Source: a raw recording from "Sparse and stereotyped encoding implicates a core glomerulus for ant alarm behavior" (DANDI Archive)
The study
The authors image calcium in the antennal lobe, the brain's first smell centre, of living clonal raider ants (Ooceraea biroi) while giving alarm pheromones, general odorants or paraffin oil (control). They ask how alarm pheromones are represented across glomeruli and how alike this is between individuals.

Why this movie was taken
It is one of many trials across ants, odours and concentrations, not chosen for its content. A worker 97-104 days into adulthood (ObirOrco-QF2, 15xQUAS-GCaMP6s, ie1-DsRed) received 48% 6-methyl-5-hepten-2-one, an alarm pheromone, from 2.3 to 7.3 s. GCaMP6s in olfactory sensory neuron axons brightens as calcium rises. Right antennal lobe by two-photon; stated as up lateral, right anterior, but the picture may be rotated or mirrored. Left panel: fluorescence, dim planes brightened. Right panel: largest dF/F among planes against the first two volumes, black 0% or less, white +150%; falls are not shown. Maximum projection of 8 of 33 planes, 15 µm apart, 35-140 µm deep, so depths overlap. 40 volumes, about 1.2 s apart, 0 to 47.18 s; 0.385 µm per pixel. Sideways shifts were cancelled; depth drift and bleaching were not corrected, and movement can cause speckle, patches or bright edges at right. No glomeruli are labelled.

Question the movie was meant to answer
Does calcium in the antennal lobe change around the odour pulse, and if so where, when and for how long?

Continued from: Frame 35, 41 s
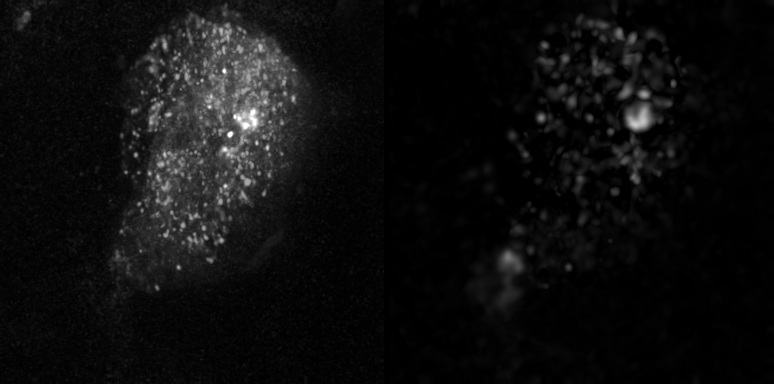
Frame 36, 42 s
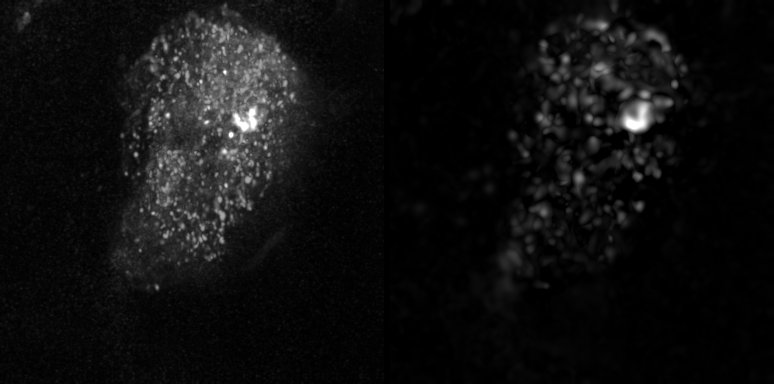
The sensory terminals in the neighbour of the central patch return to very high apparent calcium about 35 s after the valve closed, so the strong phase that began near 36 s was only interrupted. The patch recovers within one volume, nearing the display limit along one flank, and GCaMP6s beneath it gathers from a diffuse glow back into bright spots. Movement clearly contributes: speckle rises across much of the lobe, and the cluster and haze at the weakly labelled end largely clear. A fall and rebound tied to shifts in both directions makes true calcium clearance at 41 s unlikely to be the main cause.

The small spot bordering the patch holds its place and roughly its strength while the patch surges, so nearby tissue does not all brighten together. Some renewed firing is therefore possible, but so is a depth change that favours this glomerulus. The notch stays on the same side, and no second glomerulus shows a comparable rise.

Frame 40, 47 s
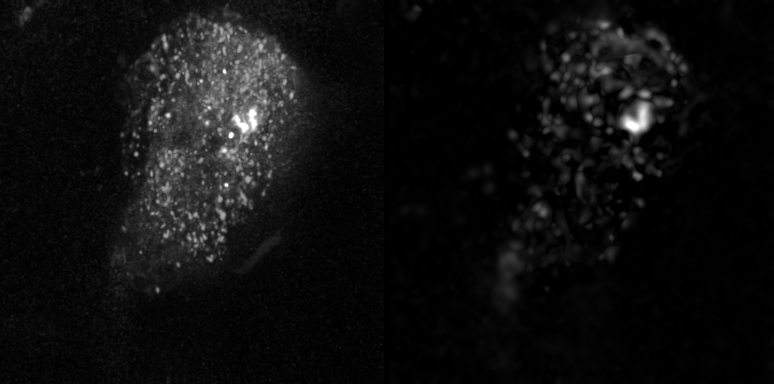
The sensory terminals in the neighbour of the central patch still show very high apparent calcium when recording ends, almost 40 s after the valve closed, so this movie never captures their return to baseline. The patch holds its strength to 44 s, dims markedly at 45 s and recovers within a volume, while its place and notch persist. During the dip, GCaMP6s beneath it turns diffuse, the slender outside structure fades and haze strengthens at the weakly labelled end. This resembles the 41 s dip, so movement explains both better than calcium clearance. At the last volume speckle falls across mid-lobe, yet the patch stays strong, only slightly narrower. The terminals around it are arranged much as at 10 s, but the patch is now more than twice as strong.

One region becoming active during the pulse and staying raised fits input from ketone-sensitive neurons, prolonged by lingering odour or continued firing. However, small spots bordering it also persist in these late volumes, so displacement may inflate its final strength. No second glomerulus shows a comparably lasting response.

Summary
Olfactory sensory neurons carry odour information from the antenna to glomeruli in the antennal lobe, where calcium entering their terminals triggers transmitter release. GCaMP6s reports that calcium. Before odour, most of the lobe stayed near baseline. During the 2.3-7.3 s pulse, two neighbouring glomerulus-sized regions rose. The central one was clear at 4-6 s, faded by 10 s, and returned only weakly, in the same shape, at 15-18 s. Its neighbour, already about a quarter above baseline at 2 s, reached about half above baseline as the pulse ended and stayed raised until recording ended at 47 s. Its signal did not simply decay: it had high points near 12, 15, 17-18, 21, 27, 30-31, 36-40 and 42-44 s, with dips between them. Most swings came with lobe-wide speckle changes, so brain movement explains much of their size. Even when the lobe returned close to its starting position, at 19-34 s, the region was still 25-40% up, so continued sensory firing, perhaps driven by lingering ketone, probably sustained the calcium. An irregular cluster near the edge and several smaller spots came and went, the cluster already before odour, and are not odour responses.

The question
Partly. Calcium probably rises around the pulse in one glomerulus-sized region beside the lobe's middle. It strengthens at 6-7 s, remains at 10 s, is intense at 21 and 36 s, and is still raised at 47 s, so its duration is at least about 40 s and its end is not captured. A second, central region may respond briefly at 4-6 s. No other region gives a convincing lasting response in the eight planes shown. In another 48% trial from this ant the same region also rose and stayed up, but only from about 11 s and with a lobe-wide shift; with 3% ketone it rose only intermittently, and the central region did not repeat clearly. The exact onset, true size and later fluctuations remain unclear, because the lobe was already shifting at 2 s, the baseline is only two volumes, and there is no paraffin oil trial here.

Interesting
1. The lasting region is stronger late than during odour. In volumes where the lobe lies in nearly the same position, it rises from about 30% above baseline at 5 s to more than 80% at 38 s, which movement explains poorly; near the starting position, however, no growth is seen from 19 to 34 s. Its neurons may keep firing, or ketone may linger. I am moderately sure that calcium stays raised, and less sure that it grows: in another ant given propionic acid, a region also climbed until the end, so late growth is not special to this ketone. Measuring odour at the antenna, repeating with paraffin oil, and adding a calcium-insensitive red marker to sensory axons would separate these.

2. A notch stays on the same side of this region from 18 to 47 s. Axons may innervate or activate the glomerulus unevenly. I am fairly sure the notch recurs, but its cause is uncertain, since its width changed with movement. Finer depth sampling with a synaptic stain would test this.

3. The central region faded by 10 s while its neighbour persisted, even though the surrounding tissue then lay much as it had at 4 s. Neurons with different receptors may adapt at different rates, giving the pheromone a time code as well as a spatial one. My confidence is low, because the central region flickered again later with movement and did not repeat in the second trial. Repeated pulses across concentrations, with depth correction, would show whether the difference is reproducible.

